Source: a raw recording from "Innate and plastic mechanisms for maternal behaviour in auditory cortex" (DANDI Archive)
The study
The authors image calcium in auditory cortex neurons of female mice during pure tones, recorded pup distress calls, and calls morphed to be faster or slower. They ask how much of the cortex's sensitivity to pup calls is innate, and how experience with pups and oxytocin shape it.

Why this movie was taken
This virgin female was co-housed with a mother and litter and tested for pup retrieval every 12 h. Slowed calls were played during co-housing while her oxytocin neurons were inhibited with halorhodopsin. Imaging was 24 h after her first retrieval; pup calls with changed intervals between syllables were played, at times not stored. Two-photon imaging in vivo, one grey panel: synapsin-driven GCaMP6f in neurons, brighter as calcium rises with firing; cell types are not separately marked. The clip covers 0 to 59.14 s (232 frames, about 3.9 per second), cut from raw frames 172-405 of 1220. Running mean of 3 frames (0.8 s), light smoothing, fixed contrast, gamma 0.7, enlarged 1.5-fold; no correction of motion or bleaching. Scale not recorded; the picture may be rotated or mirrored. The clip was not chosen for its content and may be uneventful.

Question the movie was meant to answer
Does the brightness of individual neurons change during the recording, and if so which ones, when and for how long?

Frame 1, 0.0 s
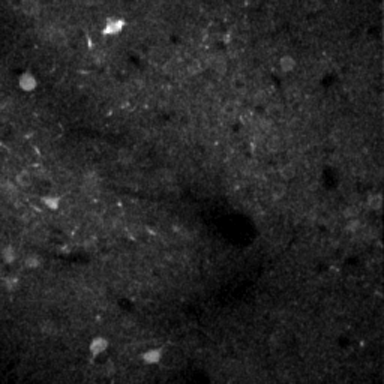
This is a patch of auditory cortex in a living mouse, where excitatory and inhibitory neurons sit in a felt of axons and dendrites fed by blood vessels. When a neuron fires, voltage-gated channels admit calcium, GCaMP6f binds it and brightens, and the signal falls over roughly a second as pumps clear the calcium. In earlier work, pup calls drove these cells more reliably after maternal experience, helped by oxytocin. Here the female has just begun retrieving although her oxytocin neurons were inhibited while slowed calls played, and altered syllable intervals test her cortex's temporal tuning. Call times are unknown, so no brightening can be tied to a call.

At the start, most neurons show little calcium signal: a few faint rings, with indicator kept out of the nucleus, barely rise above the neuropil haze. About five somata stand out, including a round cell and a triangular one that tapers into a process. Some look filled across the nucleus, which probably reflects heavy indicator expression as much as firing; one frame cannot separate these. Short bright segments and dots are probably neurites crossing the plane, and the large dark void is probably a vessel, or the shadow of one above. Change over time will show which cells are active.

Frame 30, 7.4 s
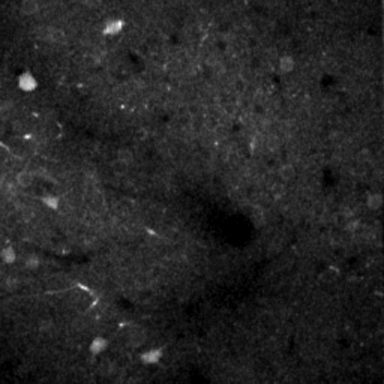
The round neuron fires soon after the start, probably in two close bursts: within 1.3 s its GCaMP6f signal rises sharply in a cytoplasmic ring, the centre fills by 2.6 s, and a second rise peaks near 4 s. Calcium enters at the membrane, so indicator in the nucleus probably responds late and recovers slowly. In cultured hippocampal neurons the envelope itself adds no measurable delay (PMC1950097), so slow spread through calcium-binding indicator is only a guess. The cell is still above its starting level at 7.4 s.

It is not alone. A smaller soma at the edge of the field, one of a close pair, rises with it, peaks near 1.8 s and has mostly faded by 7.4 s. A lower soma with a short tapering process peaks near 0.8 s and again near 5 s. The brightest soma dims early, with a small rise near 2 s, probably as an earlier calcium rise decays, while the triangular neuron stays nearly steady. Shared input is possible.

From about 4 s, a branched neurite in the lower left lights along its length, and a bouton-like spot below the round cell peaks near 5.6 s, alongside the lower soma's second rise. The surrounding tissue holds still, so these are probably calcium rises in processes, perhaps of one cell or of cells sharing input.

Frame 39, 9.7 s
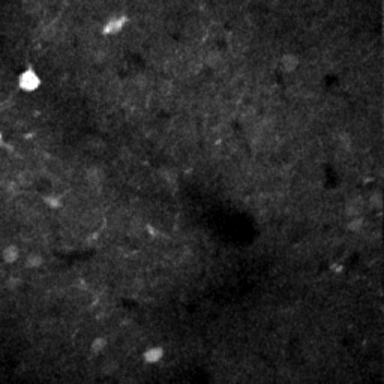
The round neuron fires again, probably in a second burst. Its GCaMP6f signal is low until about 8.7 s, forms a bright cytoplasmic ring by 9.0–9.2 s while its neighbours hold their shapes, then fills the soma and reaches the display's limit at 9.7 s. As in its first event, the rim leads the nucleus, as expected if calcium enters at the membrane and nuclear indicator responds later.

The upper soma, the brightest at the start, fires before it: its signal climbs from 7.4 s and parts of the cell reach the display limit by 8.7 s with its outline unchanged, a large rise rather than a modest one. A spindle-shaped element between the triangular neuron and the vessel also roughly doubles its signal by about 9 s. Meanwhile the branched neurite and the bouton-like spot fade in place, as expected when calcium clears. The tissue is almost motionless until 9.2 s, so calcium explains all of these better than focus.

Between 9.2 and 9.7 s the brain shifts, probably as the animal moves: somata are displaced together, thin processes vanish and others come into view. Dimming of the triangular neuron and the lower soma at this point is therefore not evidence of silence, and the round cell's final jump may be partly focal.

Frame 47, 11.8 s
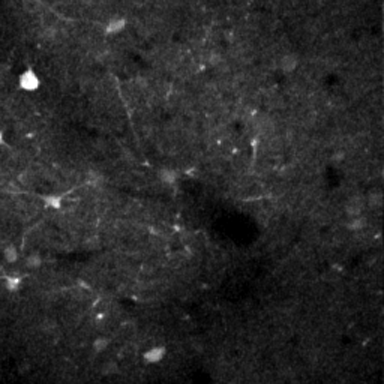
The tissue is mainly moving through the imaging plane, so most of the new brightness here does not show firing. From 10.0 to 11.8 s, thin dendrites and axon segments come into view across the whole field. Others fade, such as the curved neurite above the dark slit, while the vessel void and the larger somata barely move sideways. That fits a gradual change in depth, probably brain movement or relaxation after the earlier jolt.

The triangular neuron now shows several dendrites leaving its soma, so its earlier dimming was probably focal. It and the small soma at the lower left, which gains a bright spot and short processes, both brighten over 1–2 s. Some calcium rise is possible, but new parts of each cell are appearing at the same time.

The round neuron stays at the display limit throughout, even as its outline changes. This suggests calcium is still high, through continued firing or slow clearance, though saturation hides any decay. The upper soma keeps falling from its rise near 8.7 s, probably in part as its calcium clears, although a process appearing beside it shows that its section is changing too.

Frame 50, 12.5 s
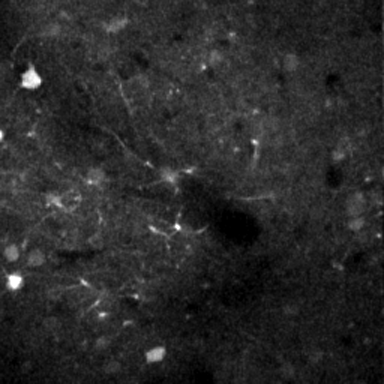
The plane is still moving through the depth of the tissue, so these neurons are being sectioned at new levels and firing remains hard to read. The triangular neuron's dendrites fade and its soma breaks into a faint patch with fine, looping processes beside it, as if the plane were leaving the cell body. Meanwhile, the small lower-left soma loses most of its short processes and fills to the display limit by 12.3 s. Such opposite changes fit a depth shift that brings its middle into view, although a calcium rise could add to its brightness.

Beside the vessel, a dim soma gains several radiating processes, and a bright spot below it becomes a branch point with three or more arms. These are probably dendrites entering the plane. The upper soma fades, probably for the same reason.

The round neuron is still very bright, but its interior has dropped just below the display limit by 12.5 s. This may be the first sign of calcium clearance, or just a new section, since its outline is also changing.

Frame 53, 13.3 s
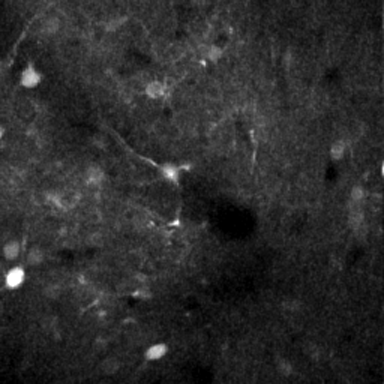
The plane is still crossing the tissue in depth, and it now reaches the body of the neuron beside the vessel. Over 0.8 s its dim centre becomes a compact bright soma, and its long process, earlier broken near the cell, joins it as one continuous dendrite. A thin strand also runs from this soma toward the branch point below, so those arms may belong to the same cell. Meanwhile, fine neurites in the lower left fade and the whole tissue shifts slightly, which favours movement over firing.

The lower-left soma stays at the display limit as its profile widens, as expected when the plane nears a cell's middle. A new ring-shaped soma with fine processes emerges between 13.1 and 13.3 s from a faint patch. Firing could contribute, but its processes appear with it.

The round neuron dims steadily while roughly keeping its outline. That strengthens the case for calcium clearance after its second burst, although partial loss of focus remains possible.

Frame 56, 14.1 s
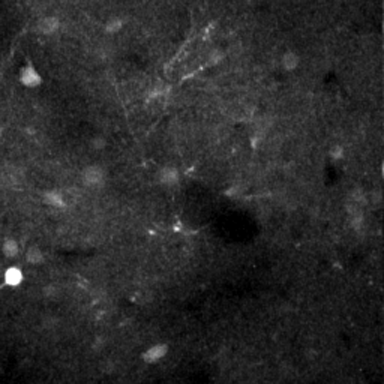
The vessel-side neuron leaves the imaging plane, so its dimming does not show calcium clearance. Its soma and long dendrite stay bright until 13.6 s. By 13.8 s only a stub of dendrite remains, and by 14.1 s the soma is a blurred disc. Calcium clearing from a stationary cell should dim these parts in place rather than erase the dendrite so abruptly. The branch point below also changes its arms, although beads on the connecting strand still fit a shared cell.

The ring-shaped soma likewise becomes a streaky patch while thin, beaded processes lengthen above it. These may be its dendrites, cut along their length, or varicose axons passing by; any calcium rise is inseparable from their arrival.

The lower-left soma stays at the display limit and becomes rounder, so its calcium cannot be judged. The other bright somata dim modestly, but the oval one also becomes uneven inside, so part of that loss is probably focal.

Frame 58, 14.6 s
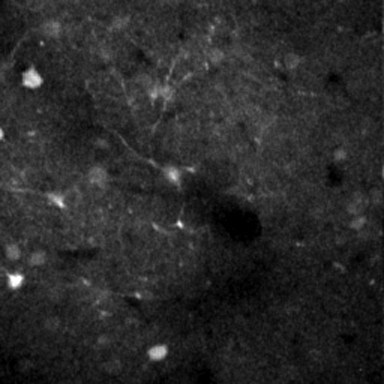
The plane swings back through the tissue, and the vessel-side neuron returns with its dendrite, so brain movement still dominates. Its soma sharpens by 14.3 s, and by 14.6 s the long dendrite is again continuous, much as at 13.3 s. Losing and regaining the same branch within about a second is hard to explain by calcium and confirms that the earlier dimming was focal. The branch point below again sends an arm toward this soma, but a gap remains, so a shared cell is still only probable.

The lower-left soma shrinks from a filled disc to a triangle with a short process, though its centre stays very bright. Its earlier size and saturation were therefore partly a matter of depth; calcium may still be high.

Several processes now converge on the former ring-shaped soma, which favours dendrites over passing axons. An elongated soma farther from the vessel brightens as its own process appears, and the oval soma becomes brighter and more even. Neither change is clear evidence of firing.

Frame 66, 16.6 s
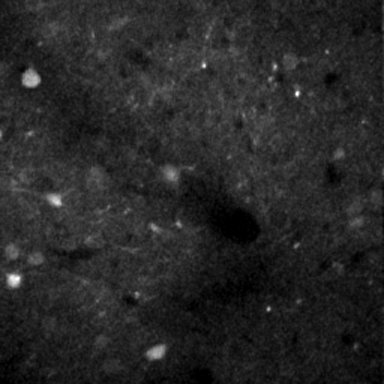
No neuron shows a clear new calcium event here; the tissue slips out of the dendrite-rich level seen at 14.6 s. The vessel-side neuron keeps its long dendrite at 14.8 s, shows only a stub by 15.4 s, faintly regains part at 15.9 s, and is a blurred disc by 16.6 s. The former ring-shaped soma loses its processes over the same interval, so brain movement again explains the dimming better than calcium clearance.

The lower-left soma rounds up and drops slightly in brightness, perhaps through some clearance, though its section is changing too. The round neuron also becomes smoother and rounder without a sharp rise, after its second burst. The pair of dim somata above the lower-left one, one of which fired near 1.8 s, now stay low and even, which argues against strong bursts in them here.

Compact puncta appear on the far side of the field by 15.4 s and stay for over a second. They are probably boutons or neurites cut crosswise at the new level; local calcium could contribute.

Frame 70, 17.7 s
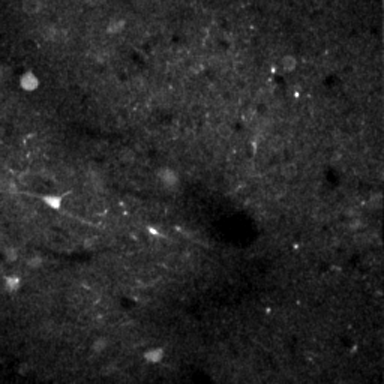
The imaging plane moves again through the depth of the cortex, this time into the dendrites of the triangular neuron above the pair of dim somata. From 16.6 to 17.7 s its soma brightens and gains sharper corners, its two upper dendrites become crisp, and a third, fainter dendrite appears by 17.2 s and lengthens toward the vessel. A calcium rise may add to this, but it does not explain the simultaneous losses: the vessel-side soma fades to a blur, and the lower-left soma turns from a filled disc into a dimmer, notched profile.

The spindle-shaped element between the triangular neuron and the vessel, which lit in still tissue near 8–9 s, changes fastest, from a dull blob at 16.9 s to very bright by 17.2–17.7 s. It tapers into a thin process, so it is probably a thick dendrite or a small soma. Its earlier rise makes calcium plausible again, but its sharpening with the depth change leaves this event unproven.

The round neuron stays even and rounded, with no sign of a burst. A dim neuron across the field shows a clearer ring, as expected for low calcium and indicator kept out of its nucleus.

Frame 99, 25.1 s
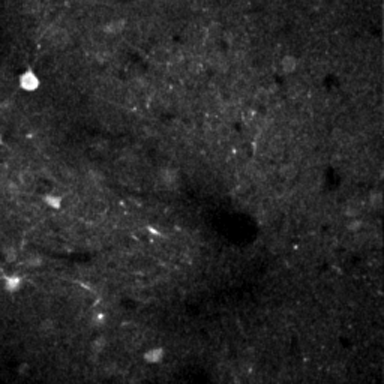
The round neuron probably fires its third and fourth bursts here. Its GCaMP6f signal jumps between 17.9 and 18.9 s to fill the soma, declines to a low near 24.3 s, and rises again by 25.1 s. The soma keeps its place and rounded outline, while the triangular and oval neurons do not brighten with it, so calcium explains this better than depth. At both rises the rim outshines the centre at first, as expected before nuclear indicator responds. Thin processes beside the soma show at both peaks, through calcium or a shared plane.

The lower-left soma roughly follows this time course, which could mean common input. However, its own processes sharpen at 25.1 s as the triangular neuron loses its dendrites, so focus contributes.

From about 18 s the surrounding neuropil changes little, so smaller signals can be read more confidently. The branched neurite of the first seconds brightens again from about 20 s to a peak near 23 s, joined by a bright spot beside it that more than doubles between 21.8 and 23 s; both then begin to fade, which favours local calcium. A small star-shaped element appears at 20.2 s, loses its arms by 21.5 s and fades over about 3 s. It is probably a dendritic branch point; calcium or a slight depth change could explain it.

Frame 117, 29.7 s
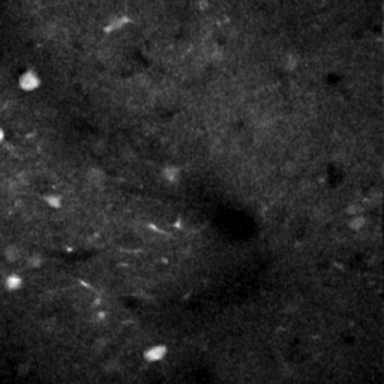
Several cells probably fire here while the tissue is nearly still. The round neuron completes its fourth burst: its GCaMP6f signal fills the centre by 25.9 s, holds until about 26.6 s, then falls gradually by 29.7 s with the soma in place, as calcium clears. The oval soma rises sharply between 25.3 and 26.1 s and then sinks slowly, with its outline and short dendrite preserved, so it probably fires about a second after the round neuron. The branched neurite and the bright spot beside it brighten a second time near 27 s.

The elongated soma at the top, which is the upper soma that fired near 8.7 s, fires again. It is faint until 27.6 s, more than doubles by 28.4 s and is already falling at 28.9 s. The surrounding neuropil barely changes at its rise, and its ends were also brightest in its earlier event, so calcium is more likely than a new section.

The triangular neuron's dendrites return by 25.9 s and fade again, so their absence at 25.1 s was focal. Between 28.9 and 29.7 s the brain moves: neurites dim, the vessel-side soma re-emerges, a soma appears at the left edge, and the bright spot beside the spindle gains arms. That spot is probably the earlier branch point. The top soma's later dimming and the oval soma's change in shape are mixed with this shift.

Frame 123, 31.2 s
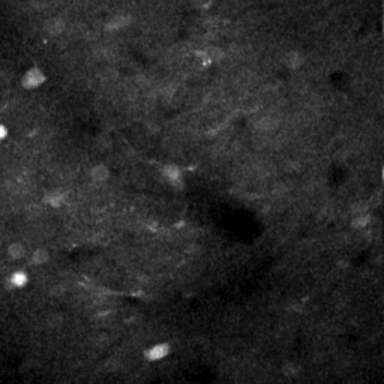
The brain makes a brief excursion in depth and then swings back, so cells are traded in and out of the plane and none shows a clear calcium event. From 29.7 to about 30.5 s the vessel-side soma fades and the lower-left soma dims, while the triangular neuron brightens and shows an upper dendrite. By 31.2 s all three have reversed: the vessel-side soma regains processes on both sides, the lower-left soma is again very bright, and the triangular neuron is a faint patch. Such opposed, reversing changes, with a sideways shift of the whole tissue at the end, fit movement better than firing.

Fine beaded strands near the top appear only around 30.2–30.7 s, probably axons with boutons crossed at that depth. The pair of dim somata sharpens into even discs by 31.2 s without strong brightening, again suggesting low calcium. The round neuron dims further, perhaps through continued clearance after its fourth burst, but its outline becomes angular by 31.2 s, so focus contributes.

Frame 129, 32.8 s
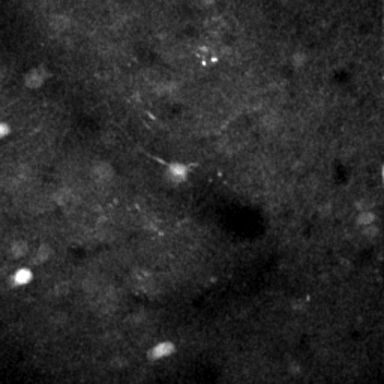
The brain again carries the tissue through the imaging plane, so most changes here reflect which part of each cell is sampled. The vessel-side neuron regains its long dendrite by 31.5 s and keeps it to about 32.0 s, while the branch point below sends an arm toward its soma without visibly joining it. By 32.8 s the distal dendrite is gone, yet the soma is brighter and rounder, probably because the plane has moved nearer its middle; a small calcium rise is possible.

The lower-left soma fills to the display limit at 31.5 s, narrows and dims at 32.3 s, then refills as an oval, again following shape more than firing. The round neuron dims and rounds up, so any continued clearance is mixed with focus.

Near the top, one bright bouton or varicose neurite gains brightness, through local calcium or the depth change. It looks like a cluster of spots by 32.8 s, but the whole tissue is jumping sideways then, and averaging frames across the jump records the same spot at more than one place.

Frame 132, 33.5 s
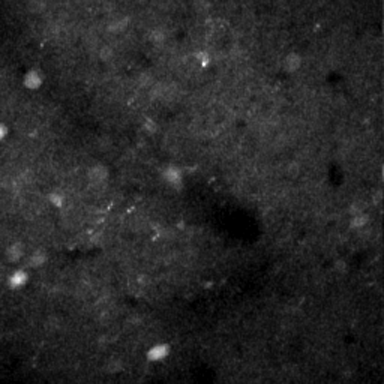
The brain moves again, carrying the vessel-side neuron out of the imaging plane as the triangular neuron re-enters it. The vessel-side soma keeps its long dendrite at 33.0 s, but by 33.5 s the dendrite is gone and the soma is a blur. The triangular neuron meanwhile condenses from a diffuse patch into a small, sharp-edged body. This repeats the earlier exchange between the two cells, now with the whole tissue shifting sideways, so neither change is good evidence of calcium clearance or firing.

The lower-left soma stays at the display limit until 33.3 s, then shrinks and dims, probably because less of it is sampled. The round neuron becomes brighter and more compact; a small calcium rise is possible, but its refocusing coincides with the shift.

Between the triangular neuron and the vessel, rows of puncta sharpen, probably varicose axons or beaded dendrites reached at this depth; some of the close pairs are probably single beads recorded twice during the sideways jump. The doubled spots near the top become one again as the tissue returns, so the number of boutons there did not really change, and the remaining spot is still bright.

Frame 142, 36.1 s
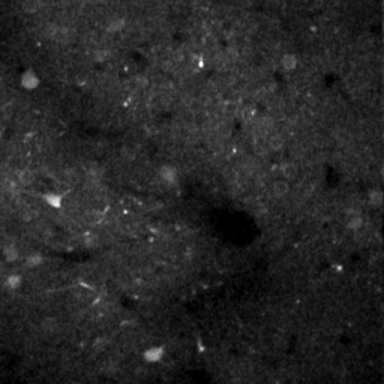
The imaging plane sinks or rises back into the level where the triangular neuron has its dendrites, slowly at first and then quickly after 35.6 s. This neuron blurs at 34.1–34.3 s while the vessel-side soma brightens, returns by 34.8 s, and by 36.1 s is very bright and sharp-cornered with a dendrite on each side. A calcium rise may add to it, but the vessel-side soma fades to a blur and the lower-left soma shrinks and dims over the same interval, the exchange expected from brain movement.

Two neurite segments in the lower left are faint at 35.6 s and crisp by 36.1 s, joined by a long thin strand. They are probably the branched neurite seen earlier. Its return here coincides with the depth change and is likely focal, unlike its rises near 5 and 22 s in nearly still tissue. A process beside the oval soma sharpens from 34.8 s, as that soma later dims and becomes angular.

The round neuron gains a tapering tip, probably the base of a dendrite, without a sharp brightening. The pair of dim somata does not rise in this interval, so neither shows a strong burst here.

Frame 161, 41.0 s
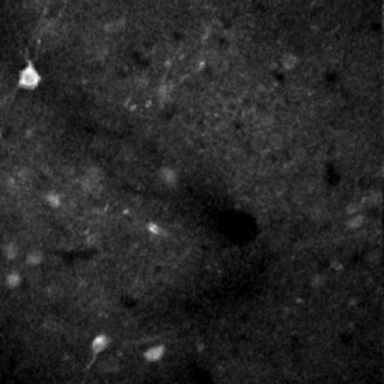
The round neuron probably fires its fifth clear burst. Its GCaMP6f signal is low and even through 39.7 s, forms a brighter rim by 40.2 s, and by 41.0 s is an intense ring around a dimmer nucleus, again as expected early in a calcium rise. The rise begins while the triangular neuron is still sharp, before the largest depth change. The neuron's processes above and below the soma now show too, through calcium, focus or both.

Before this, the tissue drifts through levels rich in neurites. The triangular neuron shows branched upper dendrites at 37.6–38.4 s, then a long process toward the vessel at 39.4–40.2 s, and is a blurred patch by 41.0 s. The spindle brightens over about 2 s to a peak near 39.5 s and then dims; calcium is plausible, but this overlaps the drift. Near the top, neurites converging on a faint soma appear, fade and return, which favours focus; this is where the ring-shaped soma stood earlier.

The lower soma beside the oval one, which fired twice in the first seconds, goes from a faint patch at 40.2 s to bright, with a tapering process, by 41.0 s. It rises within about half a second of the round neuron and already begins before the main shift, so it is probably firing too, though the shift may also bring more of it into view.

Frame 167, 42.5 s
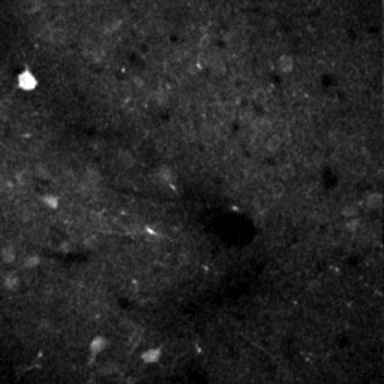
The round neuron's fifth burst reaches its full calcium signal. Its nucleus, still dimmer than the rim at 41.2 s, brightens by 41.5 s, and by 42.0 s most of the soma is at the display limit. Nuclear indicator has probably responded within about a second of the bright ring, as in its earlier bursts, though averaging blurs the exact delay. Its processes above and below fade while the soma brightens, so better focus is an unlikely cause.

Elsewhere the plane changes depth. The triangular neuron regains sharp corners, while the vessel-side soma blurs and the lower-left soma dims, the familiar exchange. The spindle narrows into an intense sliver by 41.7 s, and a fine strand later runs from it toward the triangular neuron, so it is more likely a dendrite than a soma. A bright spot appears at the vessel's edge, probably a process newly crossed.

The lower soma beside the oval one loses about a quarter of its brightness by 42.5 s while its outline and tapering process stay recognisable. That gradual fall in place fits calcium clearing after a burst, although some of the process's blurring is focal.

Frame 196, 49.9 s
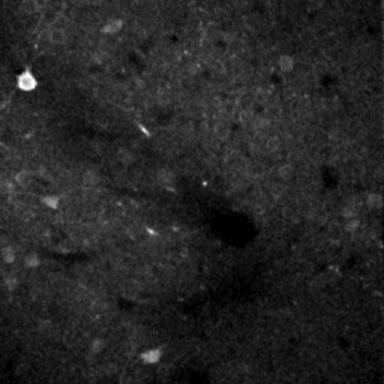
The round neuron clears most of the calcium from its fifth burst, then probably fires again. Its soma stays near the display limit to 43.8 s, drops sharply by 45.1 s, and declines more slowly to a low near 48.6–49.2 s. The lost brightness fits calcium removal, though slight blur at 45.1 s may exaggerate the first drop. By 49.9 s a bright rim surrounds a dimmer nucleus in the same place, the early stage of its previous rises. This is its sixth burst since the start; the spacing is irregular, and without call times its cause is unknown.

The triangular neuron blurs at 45.1 s, then recovers without a burst-like rise. The elongated top soma begins to brighten at 44.3 s, is again brightest at its ends, and dims smoothly over about 3 s, so a small burst is probable although the jolt near 45 s blurs the onset. The spindle rises from 43.5 to 44.8 s and then fades over about 4 s, much as in its earlier events. The lower soma beside the oval one continues its smooth decline, with its process visible until about 43.5 s, as expected for calcium clearance; the oval soma stays steady.

A neurite segment between the round neuron and the vessel, faint at 48.6 s, is intense by 49.9 s. Local calcium is possible, but other fine strands emerge too.

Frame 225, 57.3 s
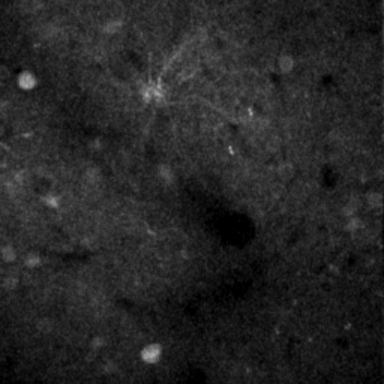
The round neuron completes its sixth burst and then clears calcium. Its dim nucleus fills with signal by 51.2 s, leaving the soma nearly uniform and close to the display limit, and its GCaMP6f signal then declines over about six seconds. Until 56.1 s the outline holds and the triangular neuron keeps its shape, so clearance explains this better than focus. The last drop is less certain, because the process above the soma vanishes with it. The oval soma fires within about a second of it: it brightens from 49.9 to 50.9 s with its outline and short dendrites intact, then fades slowly.

In the still tissue before 56.1 s, two bright puncta light up on the far side of the star's later site, probably boutons with local calcium. After 56.8 s the brain jolts: the triangular neuron blurs, the oval soma rounds from an angular profile into a disc, and the neurite segment seen at 49.9 s has already faded in place, as its calcium probably cleared. A star of processes appears between the round neuron and the vessel, with long strands leaving a bright, uneven hub. It stands where the ring-shaped soma and its processes appeared at 13–15 s, so it is probably the same neuron's dendrites meeting near the soma; its arrival with the jolt favours focus over firing. The puncta look like doublets then because each is recorded at two positions during the jolt.

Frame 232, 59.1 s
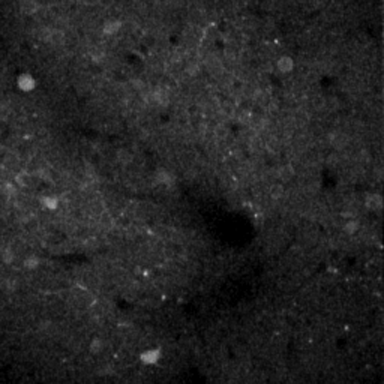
The star-shaped cell leaves the imaging plane as the brain swings back, which supports a focal cause for its appearance at 57.3 s. Its hub is at full strength for about one imaging frame (0.3 s, spread by smoothing to 57.1–57.6 s), shrinks by 57.9 s and is a faint patch from 58.4 s. One process outlasts it, leaving mainly a thin, distal segment near the top. This fits an obliquely running dendrite sampled farther from its base; calcium clearance would not explain the simultaneous changes elsewhere. The oval soma becomes angular again, the triangular neuron broadens and sharpens, and a branched neurite, possibly the earlier one, emerges below the dark slit by 58.4 s. The two puncta are single again, so their doubling came from the jolt, and they have dimmed.

Faint rings with dark centres appear near the star's former site, probably quiet neurons with indicator outside the nucleus. The round neuron dims slightly further, perhaps from residual clearance, without a seventh burst. Its repeated rises remain the clearest activity; their link to calls is unknown.

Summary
Neurons in this patch of auditory cortex admit calcium through voltage-gated channels when they fire. GCaMP6f reports the rise, and pumps then clear the calcium. Activity here was sparse but involved several cells. The round neuron, at the upper left, was the clearest: it probably fired six times, starting near 1, 9, 18, 25, 40 and 50 s, usually with a bright cytoplasmic rim before its centre filled, and each signal took several seconds to fall. The top soma dimmed early, as an earlier calcium rise decayed, then fired near 8.7 s, near 28 s and probably weakly near 44.5 s. The lower soma with a tapering process fired near 0.8, 5 and probably 40.5 s, the oval soma near 26 and 50.5 s, and one of the paired dim somata near 1.8 s. A branched neurite, a few boutons and the spindle also lit in still tissue. Many faint, ring-shaped neurons showed no strong burst.

Brain movement caused much of the other change. From 9.3 to 17 s, 29 to 36 s, and briefly near 41, 45 and 57 s, cells and dendrites entered and left the plane. The vessel-side and triangular neurons repeatedly replaced each other, and the long dendrite vanished and returned within a second.

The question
Yes, individual neurons change, and for some the movie shows when and for how long. The round neuron gives the best evidence: its rises near 1, 18, 25 and 50 s come in nearly still tissue, each takes about a second to build and about 4–7 s to fall, and the cell is dim but in place at 36.1 s. The top soma's rises at 8.7 and 28.4 s, the lower soma's at 0.8 and 5 s, the paired soma's at 1.8 s and the oval soma's at 26 and 50.5 s also precede or avoid the jolts, so calcium is the likelier cause. The round neuron's 9.7 s peak and the lower soma's 41 s peak are partly mixed with movement. Changes in the vessel-side, triangular and lower-left neurons are largely focal or unresolved. Saturation hides some peaks, and missing call times prevent any link to pup calls.

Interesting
1. The round neuron brightens at the rim before the nucleus, by roughly 0.3–1.3 s. Indicator may have entered its nucleus, slowing the measured decay, and nuclear signal may truly lag. In cultured hippocampal neurons the nuclear envelope adds no measurable delay (PMC1950097), so buffering or slow nuclear indicator would be needed. I am fairly confident of the sequence, less of its cause. Faster imaging with a nuclear marker and separate rim and nuclear traces would test it.

2. The round neuron bursts at irregular intervals of roughly 7–15 s, and some rises are shared: the paired soma and lower soma rise within about a second of its first, the lower soma with its fifth, and the oval soma shortly after its fourth and sixth. In two other recordings of this field, one with pure tones and one with tempo-morphed calls, the round neuron stays dim, with only one clear small rise, so its activity here is a state and not a fixed trait, unless depth differed. It could follow particular calls, share input with those neighbours or fire spontaneously. I am fairly confident of the bursts, not of their cause. Logged calls, silent periods and cell-type labels would separate these.

3. Brain movement comes in bouts separated by calmer periods. Similar bouts occur in the same animal's pure-tone recording, so they are not special to pup calls. They might mark locomotion or arousal, which could themselves alter cortical firing. I am confident of the movement, but its link to behaviour is a guess. Video, pupil and running records, with a calcium-insensitive second fluorophore and volumetric imaging, would test it.

